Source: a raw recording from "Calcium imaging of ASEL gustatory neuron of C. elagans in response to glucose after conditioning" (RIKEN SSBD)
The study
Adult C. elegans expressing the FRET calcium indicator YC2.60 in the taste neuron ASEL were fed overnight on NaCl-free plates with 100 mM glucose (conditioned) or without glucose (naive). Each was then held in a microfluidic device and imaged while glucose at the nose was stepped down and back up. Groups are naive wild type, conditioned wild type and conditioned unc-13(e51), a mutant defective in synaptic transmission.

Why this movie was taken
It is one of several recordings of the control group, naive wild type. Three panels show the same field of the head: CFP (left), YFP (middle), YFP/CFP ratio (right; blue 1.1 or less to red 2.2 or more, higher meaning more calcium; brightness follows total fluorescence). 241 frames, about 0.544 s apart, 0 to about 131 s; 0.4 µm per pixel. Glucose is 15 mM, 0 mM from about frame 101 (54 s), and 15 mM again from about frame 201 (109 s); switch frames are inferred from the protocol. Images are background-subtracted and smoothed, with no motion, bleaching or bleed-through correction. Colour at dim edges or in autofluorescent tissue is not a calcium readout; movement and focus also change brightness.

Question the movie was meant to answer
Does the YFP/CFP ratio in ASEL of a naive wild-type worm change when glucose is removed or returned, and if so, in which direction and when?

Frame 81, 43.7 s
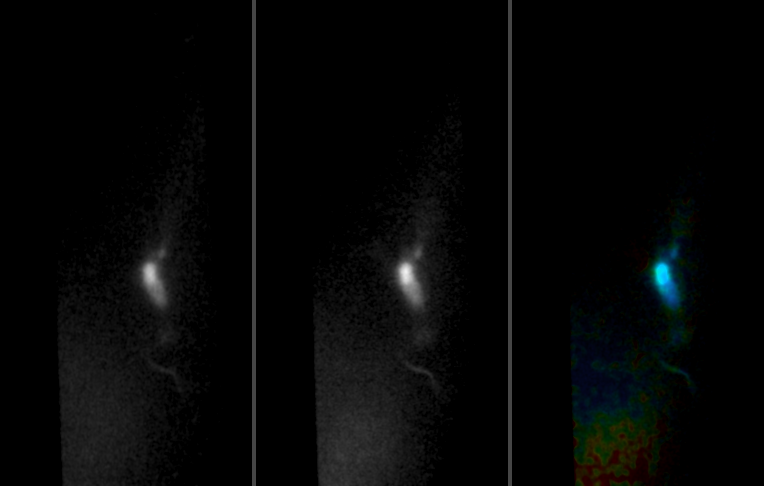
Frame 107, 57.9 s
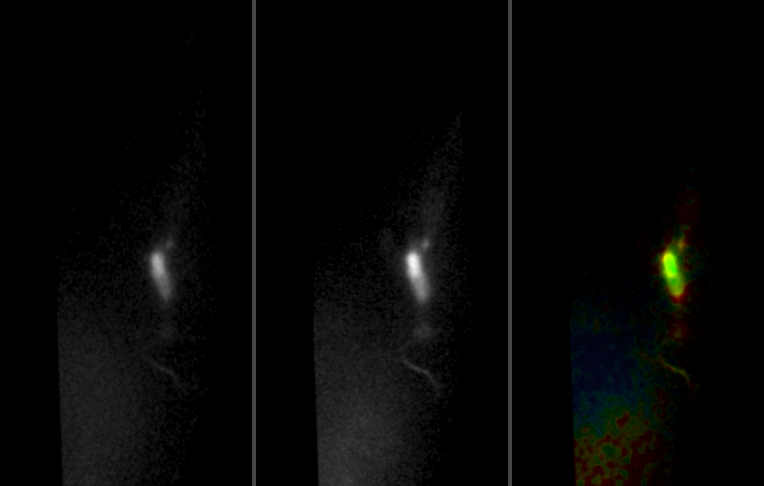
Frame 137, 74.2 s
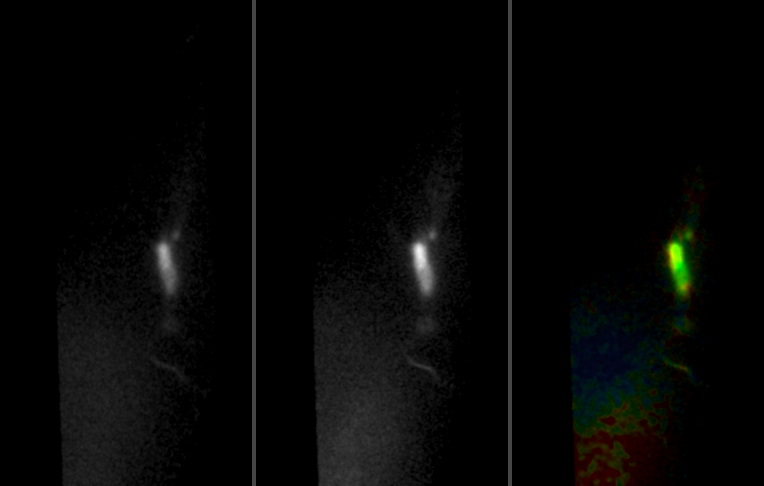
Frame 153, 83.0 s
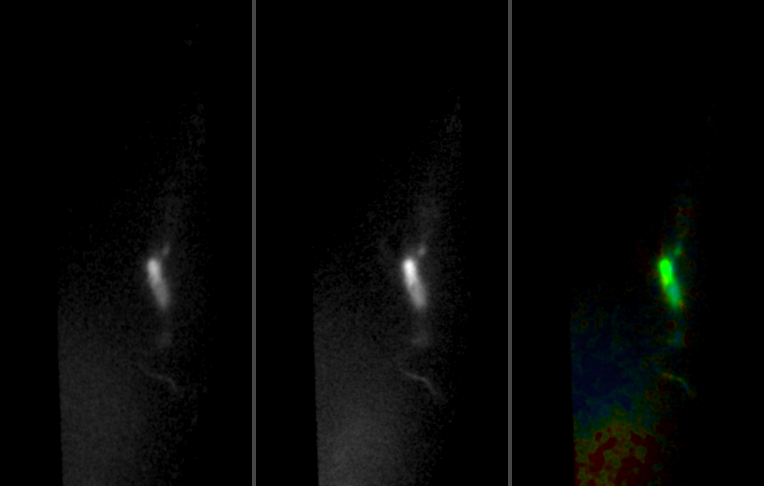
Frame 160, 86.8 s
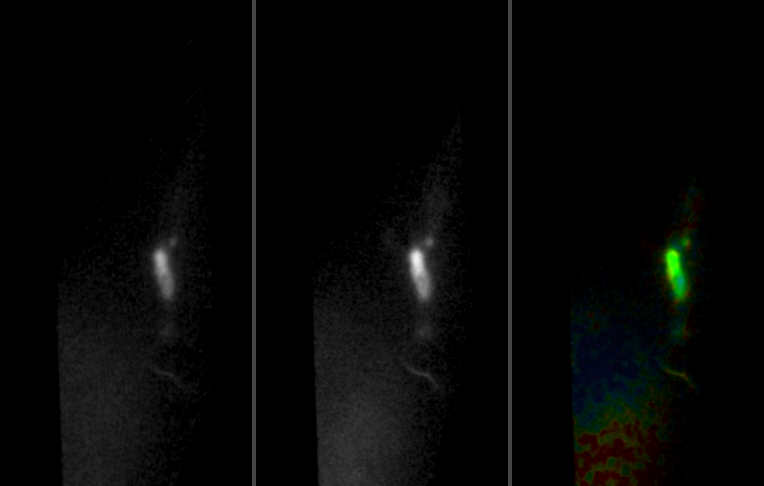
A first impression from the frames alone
A naive ASEL, known as an ON cell for salt, gives a fast and long-lasting OFF rise to glucose removal. Frames: the front of the cell body is near 1.35 up to 54.6 s, about 1.5 at 55.1 s, 1.6 at 55.7 s and 1.85 to 1.9 from 59.5 to 68 s. CFP dims while YFP brightens, with almost no head movement during the first two seconds. Established: ASEL raises calcium when Na+ rises. Inference: a rise on removal, with a near-immediate onset, suggests a glucose pathway of opposite sign to the salt pathway. This could be disinhibition within the cell, another sensor, or input from other neurons. A small osmotic, ionic or flow change at the switch could produce the same trace.

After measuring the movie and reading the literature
Salt neuron turns on when glucose is removed
A worm taste neuron known for switching on when salt rises switched on within about a second of the planned removal of glucose in all six worms examined, a response that the apparent source paper has already published and whose exact trigger these movies cannot settle.

What is untested comes first. These movies contain no mock switch, no osmotically or glycerol-matched step and no switch marker, so they cannot show that glucose itself is the cue, nor give an absolute latency.

What is seen is clear. In this naive worm the ASEL ratio goes from 1.33±0.02 to 1.49 at frame 102, peaks at 1.91 at frame 112 and averages 1.85 to frame 137; it falls below half of the rise about 45 s after the step. CFP falls 20% while YFP rises 12%. Soma, process, round spot and fibre rise together while gut stays flat. The colour change is visible in frames 101-110. Dropping near-ceiling pixels leaves the rise at x1.39.

The rise repeats at the switch in 6 of 6 worms: four naive, one conditioned and one conditioned unc-13. Onset is at frame 102 or 103, peaks are 1.42 to 2.11 times baseline, and YFP and CFP move oppositely in all six. Random circular shifts never reached the observed mean step.

Several measurements go against a tidy story. This worm also rises at about 3 s with no planned step. Naive worm 8 has an unprompted jump larger than its switch response, and rises again about 5 s or more after glucose returns. Naive worm 5 moved 18 px during its rise. Persistence varies, with half-fall times of 18 to 45 s in naive worms. In the main worm the ratio had largely declined before glucose returned, and there was no sharp fall at that moment. Gut ratio fell by about 2-11% in the other five movies, the wrong direction to explain the neuron's rise.

The direction of the response, and its contrast with sodium, are published. PMC10503759, apparently the source paper, states that ASEL responds to a glucose decrease, that ASER does not, and that unc-13 responds like wild type; its Discussion places glucose and sodium in opposite directions. It also notes that ASEL responds little to sodium in worms grown without salt, so a comparison within these naive worms is not available.

The mechanism stays open. The imaging buffer was adjusted to 350 mOsm with glycerol, and whether glycerol or osmolarity changed at the switch is not stated. The return step, also a valve event, gives no immediate rise above 6% in any of six worms, which counts against a general flow artefact but not against a directional solution difference. The unc-13 result counts against fast synaptic input only in conditioned worms; the paper concedes that peptides could contribute.

The finding is real, repeated and already reported; nothing of substance is left as new.

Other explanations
1) Solution property other than glucose (osmolarity, glycerol, flow): about 20%, untested. Methods give a buffer adjusted to 350 mOsm with glycerol, containing 15 mM glucose, but not whether each solution was adjusted separately; if so, glycerol rose about 15 mM as glucose fell; if not, osmolarity fell slightly. Against a non-directional valve or flow cue: at the return the ratio within frames 201-210 exceeds its base by at most 6% in 6 of 6, then declines in 5 of 6. Against that argument: naive 8 rises to x1.32 in frames 211-220, about 5 s or more after the return, and a directional solution difference would pass this test. The paper's ASER control (S2 caption, conditioned worms) argues against a general effect. 2) Movement, focus or bleaching: under 3%. Opposite channel changes in 6 of 6. Against me: naive 5 moved 18 px by frame 104 and the main worm 9 px by 106. Correlation of ratio change with movement is -0.05 to 0.24. 3) Background or imaging drift: under 1%. The gut region is flat in the main movie; in the other five it falls by about 2-11% (largest in naive 5, 0.842 to 0.746), opposite to the neuron's rise. 4) Spontaneous coincidence: possible for one worm, under 1% for 6 of 6. 5) Fast synaptic input: about 5%; 1 of 1 unc-13 movie responds (x1.75), but conditioned, not naive. Peptides and gap junctions are untested. 6) pH or another indicator effect: about 2%, untested.

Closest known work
PMC10503759, opened: apparently the same data, same response, same opposite-sign-to-Na+ reading and same unc-13 argument. Left as new: nothing of substance; only single-worm latency, compartment behaviour in one worm, and unprompted rises, not described in the passages read. PMC6333676, PMC6401061 and PMC8429449: seen as abstracts in a check, not opened; ASE responses to NaCl, a different stimulus.

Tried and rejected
Rejected: movement or focus; background choice; drift in imaging (gut region); saturation (dropping near-ceiling pixels leaves x1.37-2.00 in 6 of 6); display processing: the ratio came from the grey panels, not the colour panel, and although spatial smoothing and 8-bit gamma coding limit precision they cannot time-lock a rise, there is no frame averaging, and all 241 frames were used; chance coincidence. Could not be run: mock or matched switch, dye-timed latency, naive unc-13, unc-31, receptor mutants. Compartments were measured in the main movie only. A check failed on a missing module.

